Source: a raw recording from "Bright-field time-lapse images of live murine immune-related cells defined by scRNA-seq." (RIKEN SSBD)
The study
The depositors filmed single live mouse cells in bright field, then isolated each with an automated cell picker and profiled it by single-cell RNA sequencing, which gave its type. One set covers three cell lines (T cell, leukemia, hematopoietic progenitor); the other covers primary blood CD4+ T, CD8+ T and B cells.

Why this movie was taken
It is one of many recordings in a collection pairing live images with sequencing-defined cell types, and was not chosen for any event. It shows one cell of the T cell line, apparently imaged in a mixture of the three lines (inferred from the file name). Greyscale transmitted light, Nikon Ti2-E, 20x objective, one focal plane; there is no fluorescent marker, and brightness is optical contrast that depends on focus. 30 frames, 1 min apart, 0 to 29 min. The field is 32 x 32 µm, enlarged 4x from 100 x 100 pixels (0.08 µm per pixel as shown), so fine detail is limited. Contrast is fixed; no frames were dropped or averaged. The crop appears re-centred on the cell in each frame (inferred), so travel cannot be read. No treatment is recorded; medium, temperature and substrate are unknown.

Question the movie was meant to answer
What do the shape, outline and internal texture of this live cell look like from minute to minute, and do they change over 29 min?

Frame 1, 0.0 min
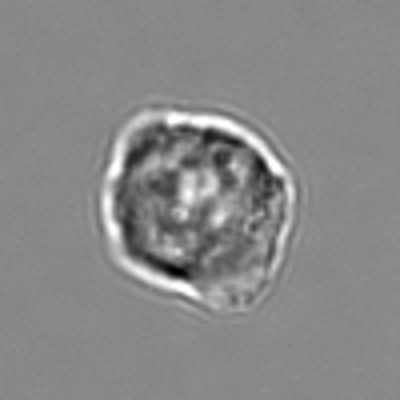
This is a single cell of a mouse T cell line, about 15 µm across, large for a lymphocyte; resting blood T cells are roughly half that width, so the size fits a growing, cycling line. In such cells a big nucleus fills most of the volume, with mitochondria, vesicles and lipid droplets packed into the thin cytoplasm around it. An actomyosin cortex under the membrane sets the shape: where it is evenly tensed the cell rounds up, and where actin polymerises or the cortex loosens, the edge spreads or bulges within tens of seconds to minutes. No stimulus is recorded, so the movie probes the cell's spontaneous behaviour before its RNA is read.

The cell now looks intact and slightly polarised. Most of its margin is steep and strongly refracting, as in a rounded cell body, but one flank flattens into a low-contrast lobe with a thin edge and a few small granules. This is probably a lamellipodium-like protrusion, though a shallow bleb or a trailing uropod would look similar in one frame. The mottled centre probably combines chromatin, nucleoli and overlying organelles; no nuclear boundary can be traced. Later frames should show whether the lobe extends, retracts or moves around the cell.

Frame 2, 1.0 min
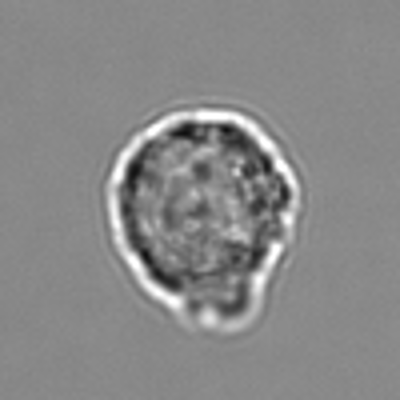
The cell has drawn its broad, thin flank into a compact knob and rounded up the rest of its body. The margin beside the lobe has pulled inward to form a shallow neck, leaving a protrusion roughly 6 µm wide and 3 to 4 µm long with a steeper, more refracting edge. This suggests cortical contraction, probably by myosin II, squeezing cytoplasm into a narrower, thicker lobe. That weakens my lamellipodium reading: a bleb or uropod-like knob now fits better, and the next frames can separate them, since blebs usually retract within a minute or two and a uropod lasts.

A faint curved boundary crosses the base of the knob, perhaps the nuclear edge, with nucleus-free cytoplasm beyond it. Granules, probably vesicles, mitochondria or lipid droplets, now stand out along the flank above the neck. The centre has lost its brightest patches and shows rounded darker spots that could be nucleoli, though a change in cell height relative to focus could account for this.

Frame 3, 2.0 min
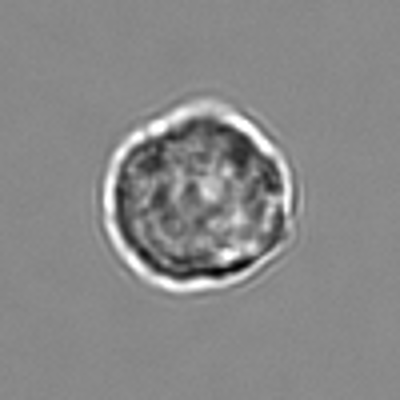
The cell has taken the knob back into its body within a minute, leaving only a shallow dent in a now steep margin and shortening from about 18 to 15 to 16 µm along that axis. Retraction this fast favours a bleb over a lasting uropod. In blebbing cells generally, actin reassembles under the bulged membrane and myosin II pulls it in, which is probably what happened here. The cell could instead have rolled, hiding the knob above or below the focal plane.

On the opposite side, the margin now rises into a low, broad bulge, about 1 µm high between two shallow shoulders. This may be a new weak spot in the cortex yielding to internal pressure, or the knob itself carried round by rotation. The granular flank has also rearranged, and bright patches lie inside the former knob base, probably displaced cytoplasm or organelles, although tilt or focus could produce the same change. No nuclear boundary is certain: the faint curve parallel to the margin may be a diffraction fringe.

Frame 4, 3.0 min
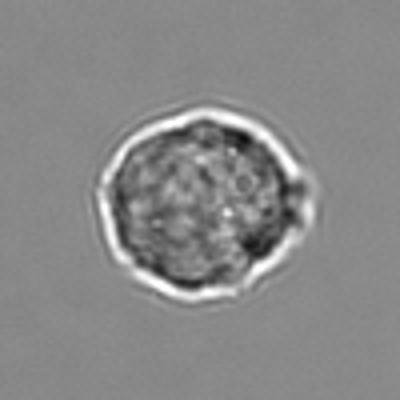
The cell has pushed out a new protrusion about a quarter turn from the retracted knob, lengthening from about 15 to 17.5 µm along that axis while staying about 15.5 µm across. The lobe is about 5 µm wide and stands only 1 to 1.5 µm above the neighbouring margin, with a thin, uneven edge. A dark boundary continues across its base and few granules lie within it. This fits a bleb, in which membrane lifts off the cortex and fluid cytoplasm enters before organelles do. It grew near where the margin was already thin at 2 min, perhaps a local weakness in the cortex. A small actin-driven ruffle, or the old knob rolling back into view, remains possible.

The low bulge opposite the former knob persists as a blunt corner with smoother shoulders, so it did not develop into a large protrusion. Inside, the bright patches at the old knob base have gone, and a ring about 1 µm across, possibly a vesicle, now stands out near the new lobe. The finer texture overall could reflect organelle movement, tilt or focus.

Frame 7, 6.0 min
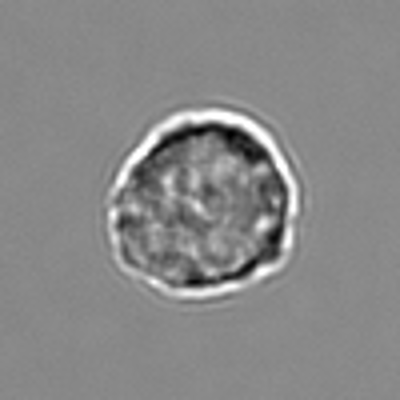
The cell keeps making short-lived protrusions and taking them back, so its cortex is being remodelled locally while the body stays close to round. The side lobe was gone by 4 min, matching the roughly one-minute retraction of the first knob. By 5 min a thin, faint flange about 1 µm deep had spread along the neighbouring flank, and by 6 min only a blunt corner remains there. The cell is now about 15 µm across both ways. Meanwhile the flank away from that corner has lost its steep edge: at 6 min a thin-edged stretch about 6 µm long begins at a small notch, perhaps where the cortex has slackened.

The lobe's quick loss favours a bleb, but the flange is thin and flat enough to be a small actin ruffle, so both kinds of edge activity may occur. Two protrusions on nearly the same flank hint at a persistently weak or active cortical region, although rotation could mimic this. The bulge opposite the first knob broadened, then flattened into a smooth margin, as expected if cortical tension was restored; this side is now one steep, unbroken arc.

The vesicle-like ring can no longer be followed, and a dark central spot appeared only at 5 min, so organelle movement cannot be separated from tilt or focus.

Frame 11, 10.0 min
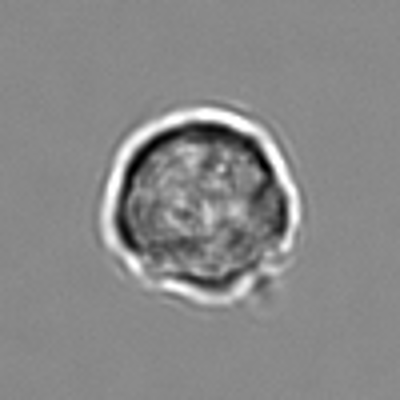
The cell protrudes and retracts repeatedly at one place, so a patch of its cortex seems to stay active while the body keeps its size. From a blunt corner of the 6 min margin, a faint, ragged flap extends by 7 min, about 4 µm wide and 2 µm long. It tightens into a small, steep knob at 8 min and is gone at 9 min, when the body is slightly oval, about 16.5 by 14.5 µm. By 10 min a similar flap has emerged there, beside an indented margin, and the body is rounder again. Roughly the opposite third of the margin stays smooth and steep almost throughout.

The flap's uneven, low-contrast edge suggests thin ruffled membrane, probably driven by actin and then drawn in by myosin II, more than a smooth bleb. Its return at the same site weakens free rolling as the explanation and suggests a semi-stable active pole, although a lasting flap moving in and out of focus could look alike.

On another flank, a shallow bulge at 7 min is smoothed by 8 min, and a paler lobe at 9 min is gone by 10 min. The internal texture changes too much between frames to follow the nucleus or single organelles.

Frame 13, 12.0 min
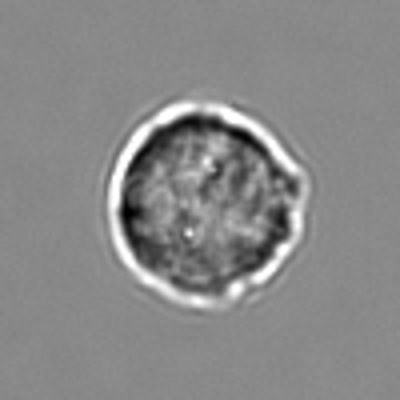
The cell shifts its edge activity along the margin, so what I called a semi-stable active pole looks less like one point and more like a broad active side. By 11 min the ragged flap has become a low, rounded lobe with mottled contents, while a thin, pale rim appears a little over a quarter turn away. By 12 min both are gone: the pale-rimmed flank is smooth and steep, and the flap site keeps only a straightened edge and a small notch, probably where cortical actomyosin has pulled the membrane in. Roughly a fifth of a turn the other way, a blunt corner present at 11 min has sharpened into a peak about 1 µm high beside a dent. It could be a new ruffle or small bleb, or the old active patch carried round by rotation.

None of these sites falls on the third of the margin that has stayed almost unbroken and steep since 6 min, so the cortex there may be stronger or better attached. A lasting tilt of the cell could look similar.

The body stays about 16 µm across, so protrusion remains local. Two refractile granules, perhaps lipid droplets, lie in similar places at 11 and 12 min, which argues against a large roll in that minute if they are the same ones.

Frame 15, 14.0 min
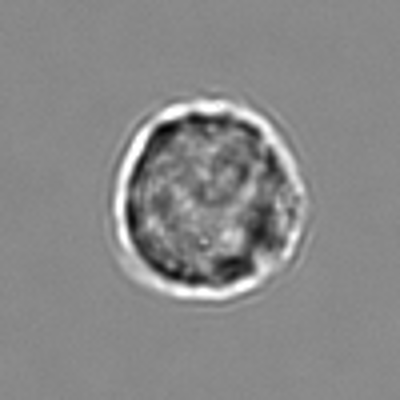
The cell keeps working its cortex on the flank that carried the peak, while the rest of the body stays rounded and about 15 to 16 µm across. At 13 min the peak has blunted into a thin, faint edge, the dent beside it has tightened, and the neighbouring notch has smoothed out. By 14 min a low, granular lobe with a thin edge occupies this flank. Darker material lies along its base, and a pale cleft marks one end, probably where membrane is folded or drawn in by actomyosin. The granules fit a ruffle or an older, refilled bleb better than a fresh, clear one.

A small notch on the opposite side at 13 min, facing the dent, is gone a minute later, so the pair was not a persisting cleavage furrow. A thin, pale rim also appears at 14 min on another flank, perhaps a small ruffle. One of the two refractile granules probably persists, shifted by about 1 µm and dimmer, which again argues against a large roll.

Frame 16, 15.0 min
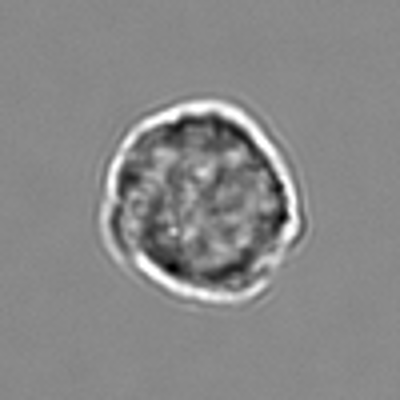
The cell draws most of the granular lobe back into its body and keeps only a shorter, ragged patch with folded, low-contrast membrane, next to a sharp corner in a flank that is now smooth and steep. This is probably contraction of the cortex with some membrane still ruffled. On the opposite flank, the thin rim has grown into a defined lobe about 5 µm long and 1 µm high. A granular zone with a ring-like body, perhaps a vesicle, lies beneath it.

The ragged patch, the rim and the remaining refractile granule, if each is the same structure, are all displaced the same way around the cell by roughly a twelfth of a turn. That suggests the cell also turned in the focal plane, so some apparent wandering of active sites may be rotation; the granule argued only against a large tumble, not against this slower turn. However, the pale cleft shows no clear matching shift, so separate local remodelling remains possible. The body is still about 16 µm across.

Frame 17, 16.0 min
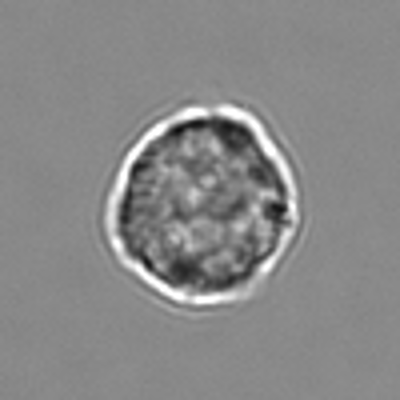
The cell draws in both active flanks and returns to a nearly unbroken, steep outline, much as at 12 min, but slightly oval, about 16.5 by 14.5 µm. The lobe opposite the ragged patch has merged into the body, leaving a slight dent where its end met the margin. The folded membrane of the ragged patch has cleared to a nearly continuous edge with only a thin, faint fringe outside it. This fits cortical actomyosin tightening these flanks, with the membrane probably drawn in or refolded; the oval shape suggests that the pull is still not equal all round.

The sharp corner persists, blunter, and a dark spot about 1.5 µm wide now lies just inside it; this may be a membrane infolding, a vacuole or a focus effect. A tiny notch has also appeared in a previously smooth margin.

The corner, the dent and a dimmer spot near the former refractile granule's place have barely shifted, so any turn suggested at 15 min did not visibly continue. The ring-like body is no longer recognisable.

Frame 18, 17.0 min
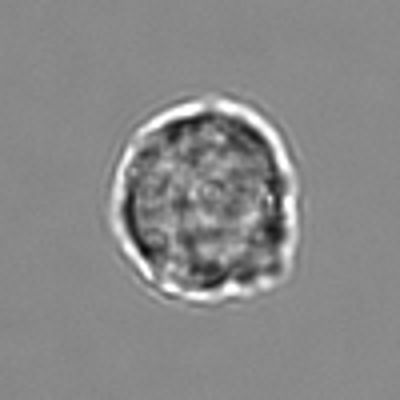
The cell reactivates the flank it had just smoothed: the ragged-patch site, left with only a faint fringe at 16 min, now swells into a squared-off lobe about 6 µm wide and 1 µm high. The tightening I inferred there was therefore brief. The lobe's thin, uneven edge and dark, granular contents suggest renewed actin ruffling, or cytoplasm with organelles pushing past a weak cortex, rather than a clear, fresh bleb.

The sharp corner beside it has flattened into a straighter edge, with a new dent a little farther along the margin. A dark patch still lies under that flank, displaced by 1 to 2 µm if it is the same body.

The tiny notch on the previously smooth margin has barely moved, so in-plane rotation alone is unlikely to have produced the lobe; this supports local remodelling. The body remains about 15 to 16 µm across. Small rings now appear inside, perhaps vesicles, but focus could reveal them equally well.

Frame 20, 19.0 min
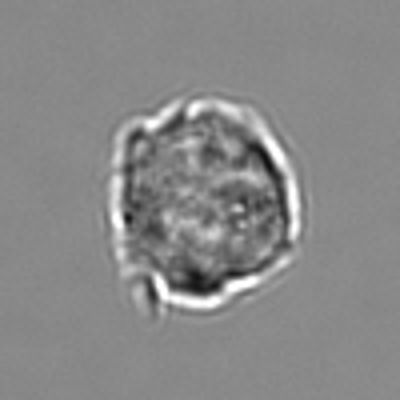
The cell changes within two minutes from a mostly smooth outline to a sharply uneven one. By 18 min it has drawn in the squared-off lobe and its margin is largely smooth and steep, though slightly oval, about 17 by 15.5 µm, because a pale cleft and low bulge break a neighbouring flank. By 19 min its outline is angular: straight edges meet at corners, and a thin, fin-like projection about 3 µm long stands out close to where the cleft was. The cleft may have been a membrane fold that actin then pushed outward. The fin's thin, striped look fits a ruffle or fold seen edge-on better than a fluid-filled bleb.

The third of the margin that had stayed almost unbroken and steep since 6 min also gives way at 19 min, with a notch, a corner and a weaker edge. The quiet side therefore lasted about 12 min. Its cortex may have lost tension or attachment, or the cell may have tilted so that another part of its surface meets the focal plane.

The tiny notch vanished at 18 min, and one lies about 2 µm away at 19 min, so it is a weaker landmark than I assumed. The refractile granules also cannot be matched between frames, so a partial roll may contribute. The body's size has hardly changed.

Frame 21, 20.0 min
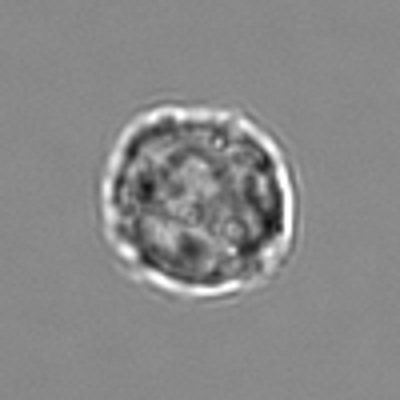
The cell releases its angular shape and rounds up within a minute, shortening from about 17 to 15 µm along one axis while staying about 15 µm across. The fin is gone, leaving only a small break in the margin near its base, and most of the straight edges have become one smooth curve. The cell probably folded or drew the fin back in as cortical tension evened out. The quick loss fits a transient ruffle, though the fin could also have tipped out of the focal plane.

Rounding is incomplete: one former corner is now a low, granular patch 3 to 4 µm wide with a thin edge and darker material along its base. This is probably residual ruffling, or cytoplasm pressing against a weaker cortex.

A ring about 2 µm across, perhaps a vesicle or vacuole, and several dark patches now stand out inside. A rounder cell may sit taller through focus, so these need not be new structures, and no nuclear boundary can be confirmed.

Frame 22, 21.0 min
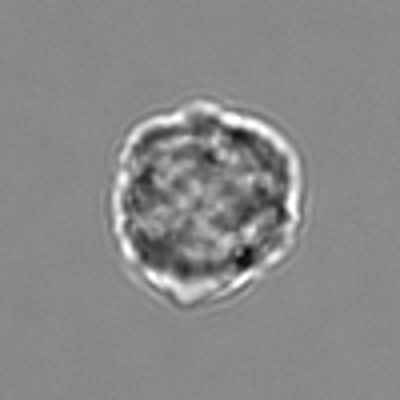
The cell loses the even tension it had regained at 20 min and pushes out at two nearly opposite points, lengthening from about 15 to 16 µm along that axis while staying about 15 µm across. One protrusion is a low, blunt bump about 3 µm wide and 1 µm high, with darker contents continuous with the cytoplasm. The other is a pointed cap about 4 µm wide, pale and free of visible granules, with the darker cell interior ending at its base. A clear cap fits a fresh bleb, but its peaked tip fits a thin ruffle or membrane fold equally well. Both arose within a minute, probably where the cortex was locally weak or actin was assembling.

The thin-edged, granular patch seems to persist beside a new corner, with a compact dark body now beneath it, so local remodelling is likelier than a whole-cell roll. The vesicle-like ring is no longer recognisable, and the centre is more finely mottled, which could be tilt or focus.

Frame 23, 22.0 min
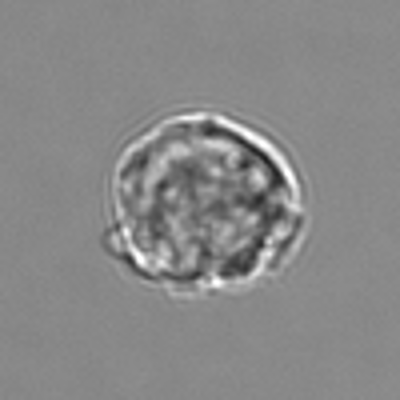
The cell loses its steep edge over most of its margin, and only about a third keeps a smooth, strongly refracting arc. Both protrusions from 21 min have largely gone: the blunt bump has sunk to a slight corner, and the clear cap has collapsed to a faint fringe, while the body measures about 14.5 to 15 µm across, from 15 to 16 µm. The rim is weaker here than in any earlier frame, and part of it is reversed in contrast, so the cell has probably tilted or moved through the focal plane. That could account for some of the apparent shrinkage and of the cap's loss, although a bleb or small ruffle could also be withdrawn within a minute.

The granular, thin-edged patch now appears as a flap about 5 µm long and 2 µm deep, with a pale zone between its faint rim and the body, probably a ruffle or membrane fold. On the opposite flank, a knob under 2 µm wide has appeared, perhaps a small bleb. It lies beside the contrast-reversed margin, so either could have come into view with the tilt instead of forming anew.

The compact dark body is now a broader patch near the same place. A pale arc inside the weakened margin could follow the nuclear edge, but this is unconfirmed.

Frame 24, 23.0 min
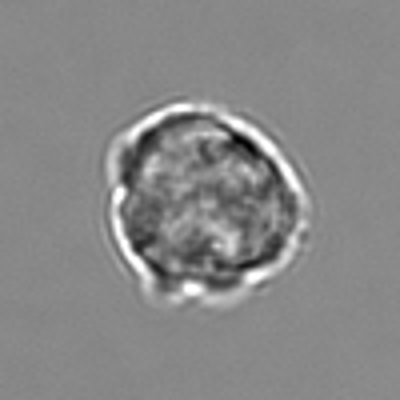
The cell shows a different set of side protrusions and again measures about 16 µm across, with a steeper rim around much of its margin. Because the rim was so weak at 22 min, part of this regained width probably reflects a return toward the earlier focus or tilt, not swelling. The flap is now a small, faint fringe, probably folded or pulled in by cortical contraction, and the small knob on the opposite flank is gone, as expected of a short-lived bleb or of one that has turned out of the focal plane. Where the clear cap had collapsed, two low lobes, each about 1 µm high, now flank a pinched point. The cortex there has probably yielded again on either side of a membrane fold.

The flank whose edge was thin at 22 min also carries a thin-edged bulge about 4 µm long, ending at a sharp notch, so protrusions now occur on at least two separate flanks. The notch and lobes do not fit one simple turn of the old structures in the focal plane, which leaves local remodelling or a roll out of that plane.

Only a fragment of the pale arc remains, so it gives little support for a nuclear edge.

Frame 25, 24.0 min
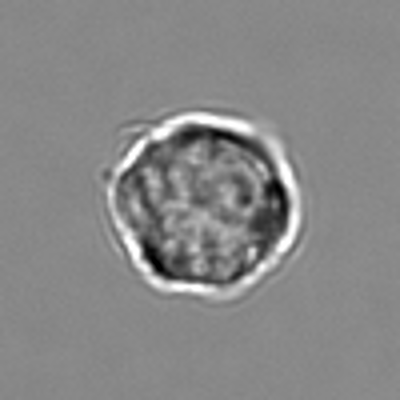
The cell pulls in most of its side lobes within a minute and compacts to about 15 µm across, from about 16 µm, so cortical tension has probably risen around most of the margin at once. The two low lobes and the pinched point between them have merged into a short, nearly straight edge, and the thin-edged bulge and its notch have become a steep facet. The outline remains slightly polygonal, suggesting that neighbouring cortical patches still pull unequally, and a pale, diffuse shoulder about 3 µm wide softens another flank.

Retraction may be incomplete at the bulge: a wisp about 3 µm long trails from a kink in the margin, and a tiny dark dot lies outside the same flank. These may be the edge of a thin membrane sheet or fold left as the body withdrew, which would fit a ruffle better than a bleb. A fine membrane fibre is also possible.

Inside, a pale ring about 3 µm across encloses a dark spot, perhaps a nucleolus or vacuole, though a focus shift could have revealed it.

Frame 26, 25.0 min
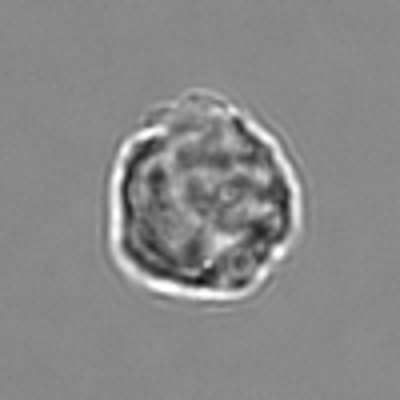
The cell breaks the tension it had regained at 24 min and pushes out one broad protrusion, lengthening from about 15 to nearly 17 µm along that axis while staying about 15 µm across. The steep margin opens over roughly 6 µm, and a thin-edged, two-part lobe 2 to 3 µm high fills the gap: a rounded cap beside a smaller, ragged flap. It emerges next to the kink that held the trailing wisp, so membrane folded there may have been reused. No dark boundary crosses its base, and the pale contents merge with the cytoplasm. The cap suits a bleb and the flap a ruffle; local cortical weakening plus actin assembly could produce both.

Elsewhere, the cortex still seems tensed: one flank is a straight facet about 8 µm long, and a notch has formed on the flank roughly opposite the flap. Ring-like bodies, perhaps vesicles, lie beneath the notch. The 3 µm ring is no longer recognisable, which weakens a nucleolus or vacuole reading, though focus could hide it.

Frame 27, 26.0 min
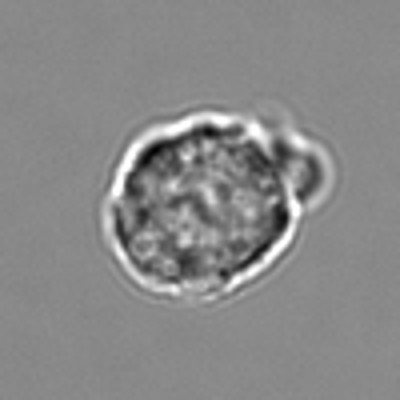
The cell now has one well-defined knob on a compact body about 15 µm across. The knob is roughly 6 µm wide and 3 µm long, with a rounded edge and a partial margin across its narrowed base. This suits a large bleb, probably fed by cytoplasm squeezed out as the cortex tightened elsewhere. It is about twice as wide as the blebs of T cells with reduced Arp3, which average 3 µm (PMC7028084). The dark zone inside its edge may be refraction at a curved surface.

The broad two-part lobe has disappeared from its former site, where the margin is steep again, and the knob lies about a fifth of a turn away. If the paired ring-like bodies, probably vesicles, are the same ones, they have moved a similar angle in the same direction. The cell may therefore have turned while the lobe rounded into this knob, although retraction plus a new bleb remains possible.

A thin-edged gap about 4 µm wide also interrupts another flank, so the cortex is not evenly tensed. The finer granular texture could reflect rolling or focus.

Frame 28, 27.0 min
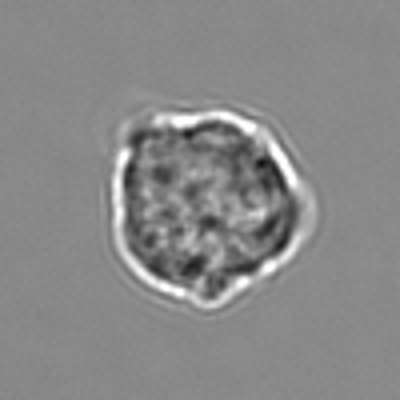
The cell takes back nearly all of the large knob within a minute, replacing its narrowed base with a straight, steep facet about 4 µm long. This rapid loss supports a bleb being pulled in as actin and myosin II rebuild cortex beneath its membrane. Just beside the facet, a low, pale cap about 4 µm long and 1 µm high remains, with the darker interior ending at its base. It could be the knob's last remnant or a fresh bleb.

The thin-edged gap has closed into a small bump about 2.5 µm wide, with dark granular contents, so cytoplasm probably pushed out where the cortex was weak. A new thin-edged corner with a faint fringe, perhaps a ruffle, interrupts the formerly steep flank roughly opposite the cap. The gap and the dark patch beside it have barely moved, so any turn suggested at 26 min did not visibly continue, which favours local remodelling.

The paired rings are no longer recognisable, and several dark spots about 1 µm wide now stand out; focus could explain both.

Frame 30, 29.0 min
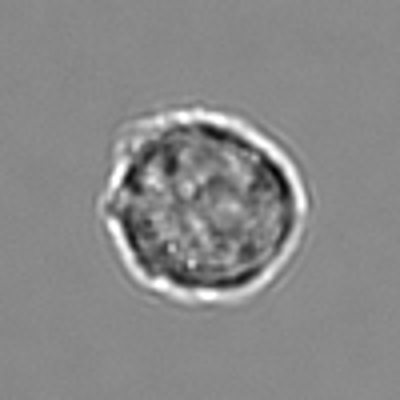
The cell ends the recording as it has behaved throughout, drawing in protrusions on most of its margin while one flank stays ruffled, still about 15 to 16 µm across. By 28 min the small granular bump has flattened, and a broad, low granular lobe occupies the flank that carried the clear cap, with a pale cleft at one end. The cap may have filled with cytoplasm and organelles, but blebs in T cells with reduced Arp3 take about 19 s to expand and 32 s to retract (PMC7028084), so a separate lobe is equally likely. By 29 min the lobe has merged into a smooth, steep arc, probably as the cortex regained tension.

The thin-edged corner from 27 min persists as a faint gap, then becomes a ragged fringe about 5 µm long. Its survival across three frames suits ruffled membrane better than one short-lived bleb. A small peak has formed beside it. Both lie on or beside the part of the margin that was quiet from 6 to 18 min, if the cell has not turned.

Two refractile granules, possibly lipid droplets, are now distinct, but the nuclear edge remains unresolved. Over 29 min the outline changes almost every minute, with one side quiet for about 12 min but no front and rear lasting to the end, and without division or obvious breakdown.

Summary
A T cell's shape reflects a balance between its actomyosin cortex, which tenses and rounds the surface, and internal pressure or actin assembly, which pushes the membrane outward. This cell stayed about 15 to 16 µm across its body for 29 min, with no growth trend, while remodelling its edge almost every minute. A broad thin flank at 0 min became a knob at 1 min and was withdrawn by 2 min. Ragged flaps appeared on one flank at 7 and 10 min. Granular lobes formed at 14 and 17 min, an angular outline with a fin at 19 min, paired lobes at 23 min and a large knob at 26 min. Most were drawn in within one or two minutes. From 6 to 18 min about a third of the margin stayed almost unbroken and steep while activity kept to the rest; from 19 min this quiet side was lost. The outline came closest to round at 4, 8, 10, 12, 20, 24 and 29 min. It ended mostly smooth, with one ragged fringe. Smooth knobs were probably blebs and ragged flaps probably ruffles, but neither pressure, actin nor myosin was imaged. Some changes could be rotation or tilt, most clearly at 22 min, when the rim weakened nearly everywhere.

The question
The movie answers partly. It is clear for shape and outline: the live cell is a rounded, slightly irregular body with a steep margin, interrupted by small, changing lobes, notches and fringes. The 0, 10, 17, 23 and 29 min frames show this, and 1 to 2 and 26 to 27 min show how fast a knob disappears. The body neither grew noticeably nor divided. It kept a quiet side for about 12 min, but no front and rear throughout.

The internal texture is answered poorly. It is mottled throughout, with granules, rings and dark patches, but apart from a few granules it is generally hardly more alike from one minute to the next than between distant frames. In another recorded cell of this line, internal spots can be followed for many minutes, so here rolling, focus change or fast organelle movement must scramble the view; they cannot be separated. The nuclear edge was never confirmed. One cell cannot define its type.

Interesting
1. One side stayed quiet from 6 to 18 min while flaps, lobes and notches formed on the rest, and then it too became uneven. A weakly polarised cortex, with stronger membrane attachment on the quiet side, could explain this. The one-sidedness is clear, but the cause is a guess: two other recorded cells had their brighter rim on a different side, which argues against one fixed lighting bias, yet a lasting tilt could mimic it. Membrane-bound beads and labelled actin or ezrin, followed in three dimensions, would separate these.

2. Near-round frames were sometimes followed by protrusion a minute later (12 to 13, 20 to 21, 24 to 25 min), as if contraction raised pressure until weak cortex yielded. However, roundness in one frame does not predict the next, so no cycle is shown at this frame rate. In T cells with reduced Arp3, a bleb expands in about 19 s and retracts in about 32 s (PMC7028084), so whole cycles could fall between frames. Imaging every few seconds with a myosin II reporter, with and without blebbistatin, would test it.

3. Pale caps (21, 27 min) and granular lobes (14, 17, 28 min) both occurred. Blebs may fill with organelles as they age, but blebs that brief would seldom last from one frame to the next, so the 28 min lobe may be a separate ruffle. Confidence is low. Membrane, actin and mitochondrial labels would help; Arp2/3 inhibition should suppress ruffles, and since lowering Arp3 makes T cells bleb (PMC7028084), it may increase blebs.

